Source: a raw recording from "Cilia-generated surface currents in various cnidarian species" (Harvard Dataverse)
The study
The authors film live cnidarians from many groups (including corals, anemones, zoanthids, octocorals and jellyfish groups) after applying a concentrated suspension of fluorescent beads, to trace any water movement along the body surface in a study of surface currents and cilia. There are usually three specimens or colonies per species, with no recorded treatments or controls.

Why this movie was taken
It is one recording of this survey, showing live Cerianthus sp., specimen #1, a tube anemone with long outer and short inner tentacles. Beads are 63-75 µm; when they were applied is not recorded. It is a single-panel, magnified colour-camera video under red fluorescence lighting. Beads are bright dots, clumps or clouds, and discs when out of focus; glow enlarges them. Cilia are not labelled and no tissue stain is recorded; tints depend on the lighting. The animal's orientation and the µm/pixel scale are unknown. The excerpt has 300 frames, 0.1668 s apart, from 15.0 to 64.9 s of a 410 s video (one frame in 5 kept, dark margins cropped). Beads can also move by sinking, leftover flow or the animal's own movements, and can stick in mucus; whole-view, focus or brightness changes can come from the camera or operator.

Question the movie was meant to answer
Do beads move relative to the animal's surface, and if so where, in which direction and how consistently?

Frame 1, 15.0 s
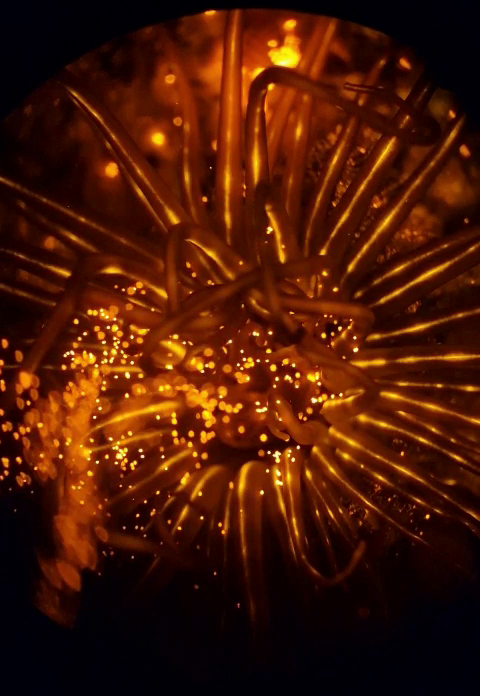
This is a tube anemone seen onto its oral disc. Long marginal tentacles ring the disc for capture, while shorter labial tentacles surround the mouth and handle food. In ceriantharians and other anthozoans, the epidermis carries cilia, mucus glands and stinging or adhesive capsules. Beating cilia can drive a thin layer of water or mucus along the surface, while muscles bend the tentacles and move food toward the mouth. The mouth opens into a ciliated pharynx with a single siphonoglyph, a groove that drives water into the gut. The beads test whether the surface carries particles, and whether it does so toward the mouth, outward along the tentacles or off the animal.

The animal is expanded: most marginal tentacles radiate stiffly, probably held out by fluid pressure in their hollow cores, so it is not in full withdrawal. A few arch or curl across the disc, where labial tentacles crowd the centre and hide much of the mouth region. Beads already lie unevenly, scattered over the central disc and packed along one flank, with few on the opposite tentacles. The blurred bead mass is out of the focal plane, perhaps on a raised tentacle or suspended in mucus. This patchiness may simply reflect where the suspension landed; one frame cannot reveal transport.

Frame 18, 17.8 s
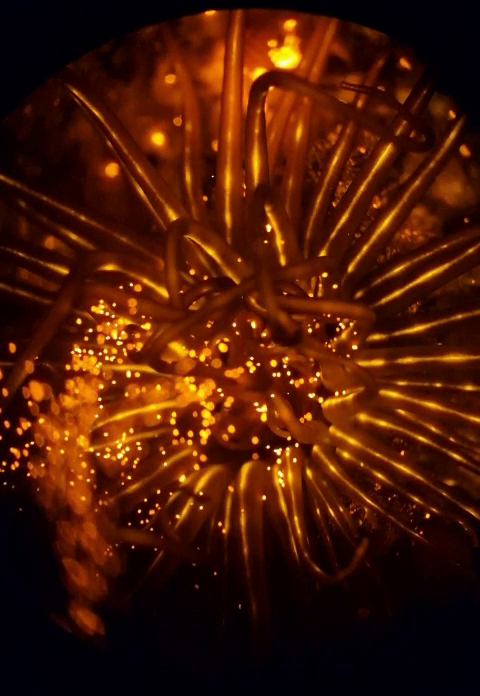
The animal stays expanded while beads at its flank travel two ways at once. The defocused bead cloud slides steadily away from the disc, and its leading bodies leave the lit area. This weakens my suggestion that it sat on a raised tentacle; a plume suspended above the focal plane is more likely. Sharper beads along the outer edge of the same flank creep the other way, inward toward the tentacles and much more slowly. Free sinking cannot send neighbouring beads in both directions. Either water circulates past the flank, or a mucus film or hidden tentacle is drawing the slower beads in. Cilia could drive such a circulation, but so could flow left from applying the beads. Beads nearer the tentacle bases barely shift.

Around the mouth, thin tentacles curl and rearrange over the disc, and one arched tentacle on the beaded flank swings outward, probably by muscular bending. A small bead cluster at the disc margin slides sideways toward the beaded flank, past a tentacle base that stays put. A curled labial tentacle leans the same way, so disc muscle may carry part of this movement. No stream toward the mouth is visible.

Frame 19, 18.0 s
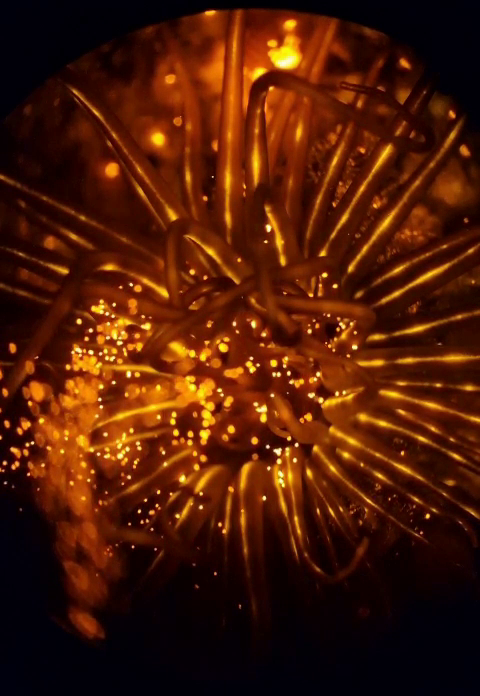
The anemone holds its posture over this sixth of a second: the marginal tentacles stay extended and the curled tentacles over the mouth keep their crossings, with no visible muscular bending. Only the defocused bead plume beside the flank clearly moves, its trailing discs slipping a little farther away from the disc, which continues the drift already seen.

Sharp beads on the nearby tentacles, around the mouth and in the gaps just beyond the flank keep their positions. With the tentacles still, the plume's shift cannot be blamed on them dragging it, which supports a suspended cloud carried by water or sinking. The still beads do not show that the cilia are idle: beads of this size may be held by mucus or resting on a surface while water passes over them. The interval is also too short to reveal slow creep toward the mouth or along the tentacles.

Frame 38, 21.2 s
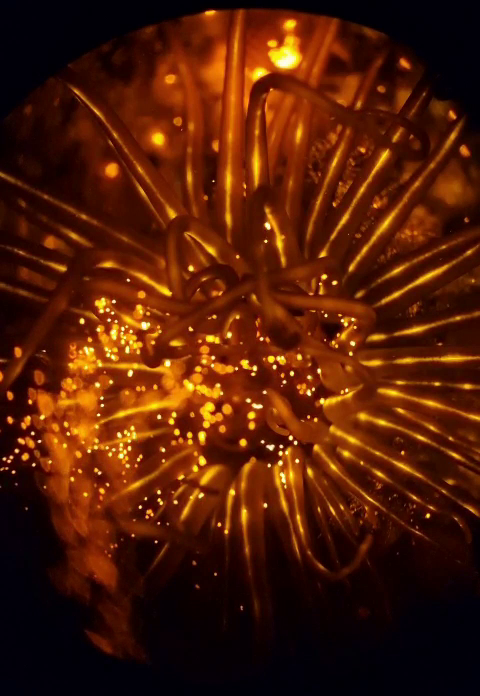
The tentacles around the mouth are still being worked by muscle, while the bead plume keeps drifting past the flank independently of them. One thin tentacle draws its curled end across the beaded side of the disc, covering a bright patch beside the mouth, and a small loop comes into view among its neighbours. The arched flank tentacle leans slightly farther outward, and the raised tentacle on the opposite side recoils its tip. The stiff marginal tentacles hardly move, so this is local bending, not withdrawal. Bead contact might provoke it, but spontaneous movement is equally possible.

The plume slides away without pulses matching the tentacle movements. Below it, beads at the flank's outer edge keep creeping inward together, and others come into view behind them. Their path crosses the plume's and partly opposes it, so a uniform drift or free sinking cannot explain both layers. The bead cluster at the disc margin also continues toward the beaded flank. Beads near the flank tentacle bases move least, and no stream runs toward the mouth.

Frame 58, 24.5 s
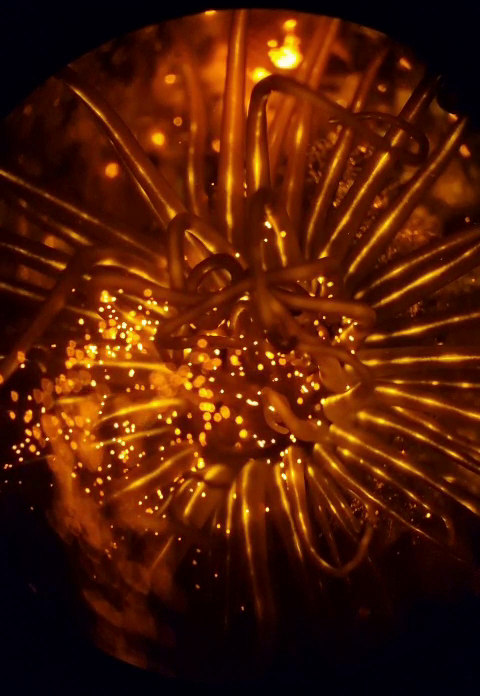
The bead plume keeps moving past the expanded animal in the same direction. Its leading bodies pass the last flank tentacles and leave the lit area, and blurred beads from nearer the disc follow. Its lower end looks broader and looser, as a cloud being spread by water would; a stretching mucus strand could look similar. The marginal tentacles beneath stay almost still, so muscle bending is not dragging the plume.

The counter-movement at the flank continues too. Sharp and mildly blurred beads at its outer edge draw inward at roughly a tenth of the plume's speed, while beads already nearer the disc turn along the flank, so the two sets crowd together. They pass a tentacle that hardly moves, so they are not simply riding on it. A near-surface inflow under a faster outward flow fits; a sliding mucus film also does.

Beside the mouth, the thin tentacle that had curled across the beaded flank draws its hooked end inward, uncovering beads. This is probably a local muscular contraction, and no food capture or delivery is visible.

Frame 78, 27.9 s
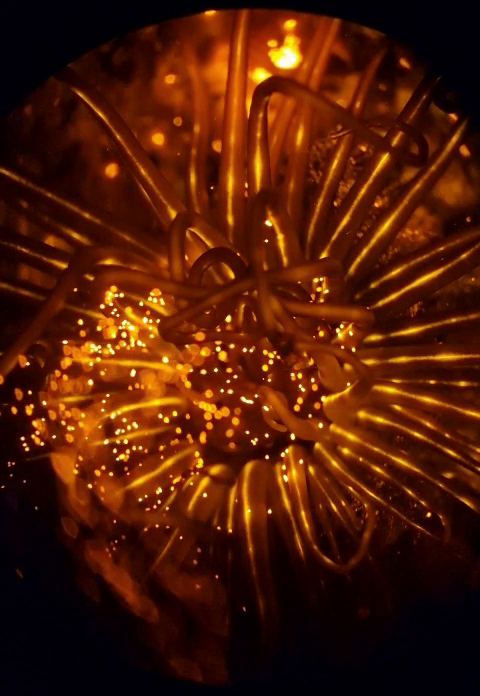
The anemone stays expanded while the bead plume leaves its flank and breaks up. Its blurred mass separates into rounded or elongated bodies with dark gaps between them, probably beads or small groups far out of focus. They slide away at an even pace, without pulses or matching movement of the tentacles below. Water must be involved somewhere at this flank, because beads at its outer edge still converge inward, about ten times more slowly, at a steep angle to the plume. A faint speck beyond the flank creeps outward on yet another path, which also argues against one uniform sheet of flow.

The curled tentacles over the mouth adjust only slightly, so muscular activity is quieter than when one drew its hook inward. The bead cluster on the disc margin keeps sliding toward the beaded flank while the adjacent tentacle base stays fixed. Beads near the flank tentacle bases are slowest, probably settled or held in mucus. Whether cilia, a mucus film or leftover flow moves the converging beads is open, and none form a sustained stream toward the mouth.

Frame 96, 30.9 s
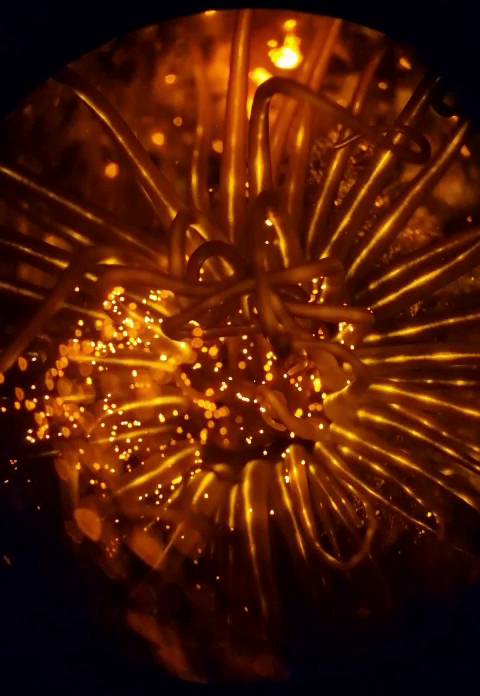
The plume's dense mass is now clearing the animal, while beads near its surface still gather at the flank. Two compact blurred bodies slide off the flank behind the fading main mass, at similar, steady speeds and along much the same path away from the disc. They cross extended marginal tentacles that stay almost still, so water or gravity is moving them, not muscle. Their smooth, rounded outlines fit beads or tiny groups far out of focus better than one continuous mucus strand. The faint speck beyond the flank keeps creeping outward at an angle to them.

Under the thinning haze, flank tentacles and sharp beads show more clearly, which is mainly uncovering. The outermost beads, however, really do change place: they continue inward and close up against the flank's edge. This slow convergence has lasted since the start of the excerpt, so a brief jolt from handling is an unlikely cause, though a lingering eddy is not excluded. Mouth tentacles make only small adjustments, and disc beads show no shared drift toward the mouth.

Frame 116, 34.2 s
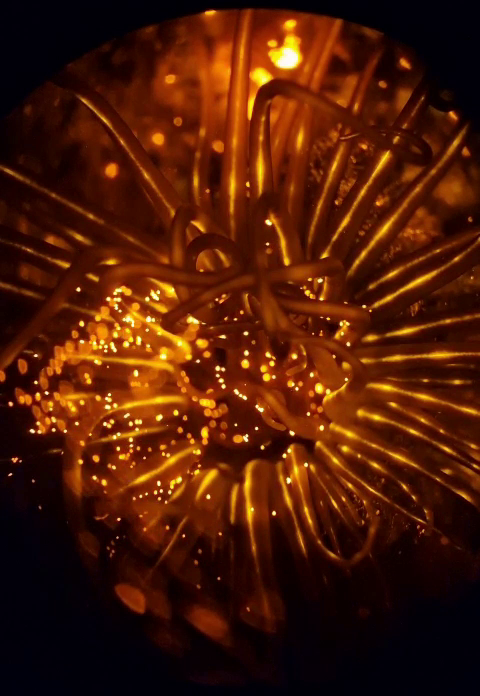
More of the bead plume is carried clear of an anemone that otherwise holds its expanded posture. The two leading blurred bodies slide past the flank tentacles at a steady pace on nearly parallel paths away from the disc, and fainter ones follow. The tentacles beneath show no matching sweep or pulse, so muscle is not driving them. Their similar lens-like outlines are those of single beads or tiny groups far out of focus, which places this layer well away from the sharp beads.

Thinning haze reveals more of a curved tentacle at the flank edge. The faint speck beyond the flank is gone, probably out of the light. The outer flank beads still move inward and crowd at the edge of the tentacle fringe, whereas beads by the tentacle bases stay nearly put. Over the first 19 s the bead cluster on the disc margin has slid roughly a quarter of the disc's width toward the beaded flank, past a stationary tentacle base. Part of that is the disc flexing, since a nearby labial tentacle leaned the same way, but the beads went farther. No shared stream toward the mouth appears.

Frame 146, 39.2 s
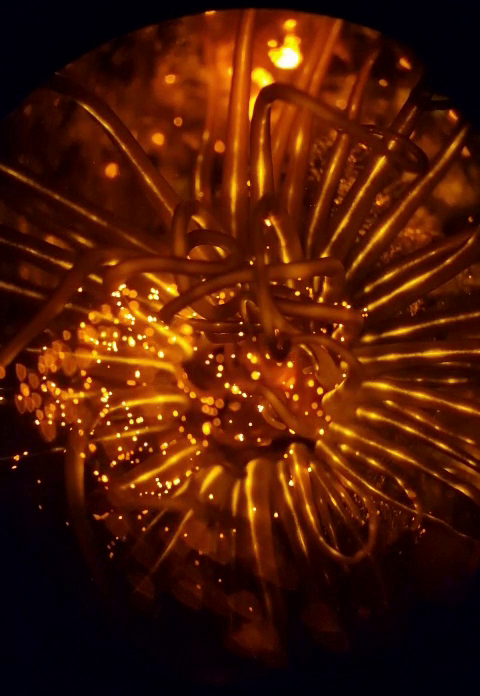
The water above the animal is still carrying beads away from the disc. The two bright lens-like bodies leave the lit area within about three seconds, and a fainter, more diffuse train follows over the same flank tentacles in nearly the same direction, while those tentacles hold still.

At the flank's edge, beads drawn in from outside now crowd together, soften and enlarge, while sharp beads on neighbouring tentacles stay in focus. They are probably being lifted off the focal plane where the inflow meets the animal. At the lower fringe one enlarged body starts to slip outward. Inflow, lifting and outflow would together make a circulation; in corals, beating cilia are known to maintain vortices beside the tissue (PMC7200650), though a lasting eddy could do the same here.

Between the tentacles over the mouth, a diffuse glow builds from about 35 s. It lies behind beads that stay sharp in front of it, so its source is deeper, perhaps fluorescent material inside the mouth or under translucent tissue. Nearby beads shift in mixed directions, and none is seen feeding it.

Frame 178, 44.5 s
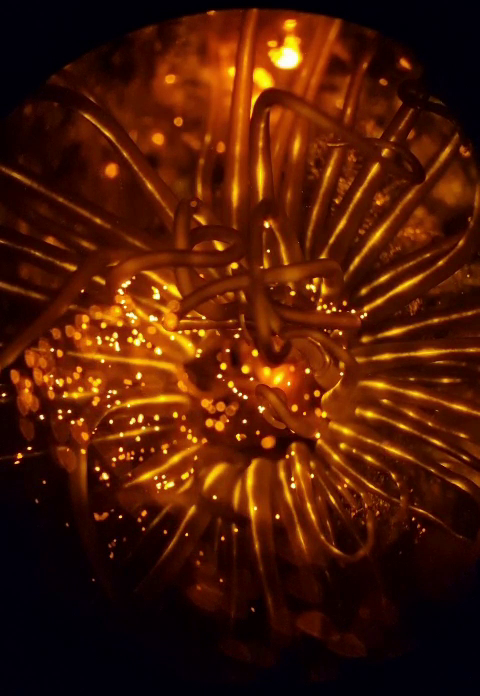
The beaded flank is now visibly feeding the outgoing stream. A bead body that had swollen out of focus at the fringe slips away from the disc, slowly at first and then several times faster as it moves off. Others at the fringe follow sluggishly, and diffuse bodies still cross the lower tentacles. A freely sinking bead should hold its speed, so this acceleration favours water that runs slower near the animal and faster above it. The inward creep of the outermost beads weakens at the same time.

Over the mouth, the diffuse glow that was already present intensifies, and from about 43 s compact bright spots sharpen inside it. They brighten in place, with no tentacle moving off them and no bead stream reaching them. Material rising toward the opening, or lips of tissue parting over it, fits better than delivery from outside, though I am guessing at its nature. The curled thin tentacles shift their crossings, and one draws back into a tighter hook. Some marginal tentacles on the opposite side bend slightly, again without withdrawal. One large blurred bead appears at the disc's edge, then sits.

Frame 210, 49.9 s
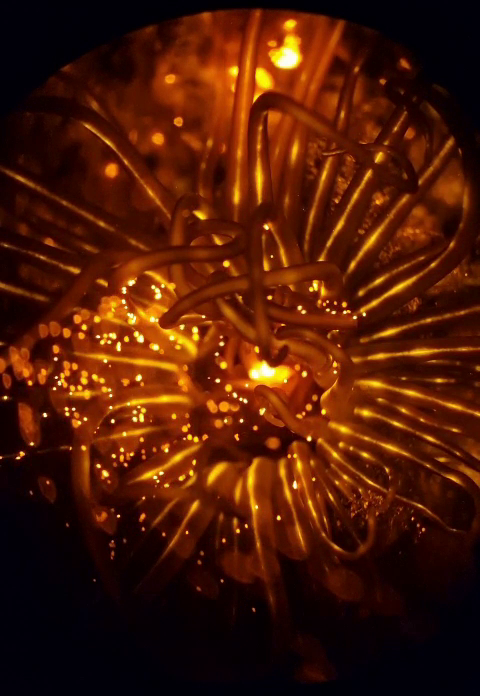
The bright material at the mouth expands while beads keep peeling off the flank into the overlying water. The spots between the mouth tentacles swell and merge, enlarging the patch about sixfold by 49 s, after which it stays steady. They grow before a neighbouring tentacle tilts away at about 47 s, so that tentacle did not start the brightening, although it later exposes more. No bead stream is seen feeding the patch. A dense clump coming up within the mouth, or an opening mouth exposing one, is likeliest; in black corals, ciliary flow sometimes ejects particles from the mouth (PMC13319206). One thin tentacle also swings its free end across the edge of the disc.

At the flank, large defocused bodies follow one another outward past the curved tentacle at steady but unequal speeds, while it stays put. On the upper fringe, mildly blurred beads begin gliding outward beside the arched tentacle. The earlier inflow at the outer edge has nearly stopped. Bead shifts around the mouth are small and mixed, with no organised transport toward it.

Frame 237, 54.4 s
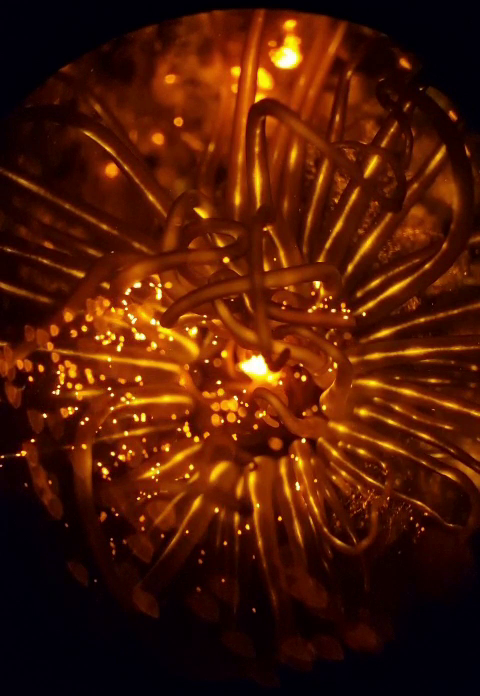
The beaded flank is still losing particles to the overlying water, and its slow outer fringe feeds that stream. Blurred beads at the fringe spread into a loose file and slip outward, while other large defocused bodies cross the lower tentacles steadily on roughly parallel paths. The fringe bodies start at about half the speed of those farther out and gain speed as they go. Similar beads sinking freely should share a speed, so this again favours water flow that is slower near the animal, though mixed clump sizes could contribute. Ciliary pumping remains unproven as the driver.

Sharp beads among the lower flank tentacles hold their places, and mildly blurred ones beside the arched tentacle continue outward. On the opposite side, a long marginal tentacle arches inward and a hooked one draws its tip in, probably by muscle. The bright patch by the mouth keeps its overall size but draws into one brighter core and shifts slightly toward the beaded flank. Blurred beads beside it bunch up by small amounts, with no stream toward the mouth.

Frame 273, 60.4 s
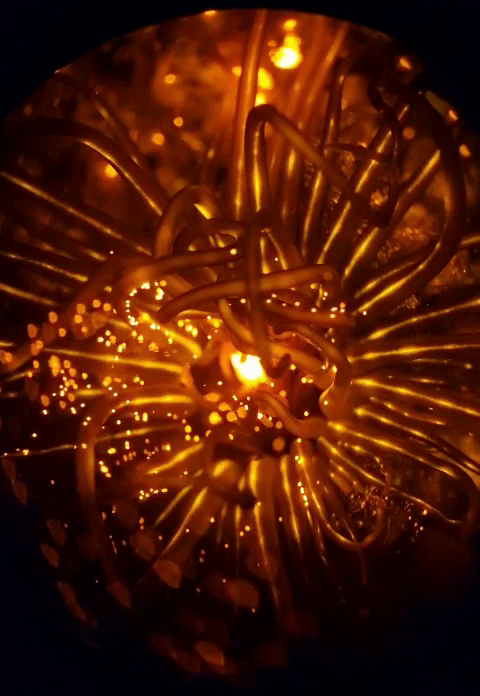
The water above the flank keeps carrying bead bodies away from an animal that stays expanded. The outer file loosens into separate bodies by about 57 s, and these travel alongside larger defocused ones crossing the lower tentacles. Once clear of the animal both groups move at similar speeds, but members of the file set off more slowly and accelerate, as expected if flow is weaker beside the tissue. As the file clears, a thin flank tentacle or mucus strand shows better beneath it, along with a few attached-looking beads. Sharp beads nearby hold their places, so the fast layer lies above the epidermis. Beads beside the arched tentacle still glide slowly outward while the tentacle itself eases inward, so it is not carrying them.

Over the mouth, the crossed tentacles shift only slightly, and a bead on one moves with it, as expected if it is stuck there. The bright patch enlarges modestly and keeps edging toward the beaded flank, while the clump beside it first merges, then loosens and thins, probably through covering or disturbance by disc muscle. No path from clump to patch can be followed, so ingestion or ciliary transport toward the mouth remains unshown.

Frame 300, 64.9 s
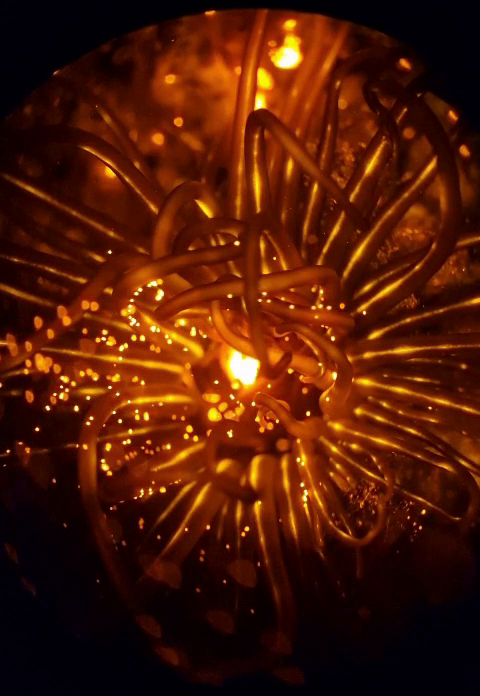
The anemone stays expanded while the bead stream above its flank thins out. The large defocused bodies over the lower tentacles continue away from the disc at undiminished speed, fade and partly leave the light, with fewer replacing them. One faint body leaves the outer bead fringe and glides across the thin tentacle or strand, whose attached-looking beads stay put. Bead supply is therefore running low, while the water's motion persists. Along the arched tentacle on the beaded side, blurred beads glide outward a little faster than before.

On the opposite side, the hooked marginal tentacle pulls its tip out of the crossing tentacles, and a neighbour now arches higher, probably by local muscle bending. Over the mouth, the bright patch grows by about half until 63 s, then shrinks slightly as a tentacle covers its upper edge. A blurred bead appears at its lower rim, but the others bunch beside it without entering, so neither feeding nor expulsion is shown.

Across this excerpt, beads moved consistently at two levels: a fast outward stream in the overlying water, and slower traffic close to the flank that ran inward for the first half minute. Some beads were visibly lifted from the second into the first. Cilia could maintain such a circulation, but no cilia are seen, and no stream toward the mouth was demonstrated.

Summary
The tube anemone spreads its long marginal tentacles for capture and works thinner, curled tentacles over its mouth. Muscles bend them, while in anthozoans epidermal cilia and mucus can also move particles. The animal stayed expanded throughout. Beads moved at two levels on the beaded flank. From 15 to about 34 s a defocused plume slid away over nearly still tentacles, and a sparser train followed to 64.9 s. Beneath it, until about 40 s, sharper beads at the flank's outer edge crept inward at roughly a tenth of that speed. From about 38 s some of these gathered, swelled out of focus and slipped into the outgoing stream, gaining speed. This looks like a circulation rather than simple sinking.

Tentacles over the mouth curled, hooked and crossed repeatedly, and by 50–65 s several marginal tentacles opposite the beads arched inward. A deep, diffuse glow built near the mouth from about 35 s. It sharpened into bright spots at about 43 s, grew rapidly to 49 s, and grew again from about 60 to 63 s.

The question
Yes, beads move relative to the animal, but the cause is not settled. The plume and its followers travel steadily away from the disc on roughly parallel paths (compare 24.5, 34.2, 49.9 and 60.4 s). Outer flank beads move inward together for the first 25 s, past a tentacle that hardly shifts (compare 17.8 and 30.9 s). A bead cluster on the disc margin slides about a quarter of the disc's width toward the beaded flank by 34 s, past a fixed tentacle base, although the disc flexes too. From about 45 s, beads beside the arched tentacle glide outward. Beads at the flank tentacle bases mostly hold. Near the mouth, directions are mixed and no inward stream appears.

Opposed directions and accelerating beads argue against sinking alone. Cilia make vortices beside coral tissue (PMC7200650), and in black corals ciliary flow rises toward the mouth and spreads toward the tentacles (PMC13319206), so a ciliary circulation is plausible. A lingering eddy, convection or sliding mucus is not excluded. Filming killed or cilia-arrested animals, or beads beside an inert model, would decide.

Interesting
The mouth patch starts as a glow behind sharp beads and brightens in place, before any tentacle moves off it. It may be a dense bead mass rising in the mouth or exposed as the lips part, or bright tissue; confidence is low. Visible beads on the disc fall from about 50 to about 30 meanwhile, though glare and tentacles hide some. Close-up filming, then examining the pharynx for beads, would test ingestion against expulsion.

Beads converge, rise and leave at one flank edge. Confidence in the sequence is good for a few bodies and low for its driver. Side-view particle tracking would show whether the loop is closed.

Marginal tentacles opposite the beaded flank bend inward increasingly by 50–65 s. The cause could be spontaneous activity, handling, light, or a spreading feeding response. Filming before and after beads, plain seawater or food extract would separate these.

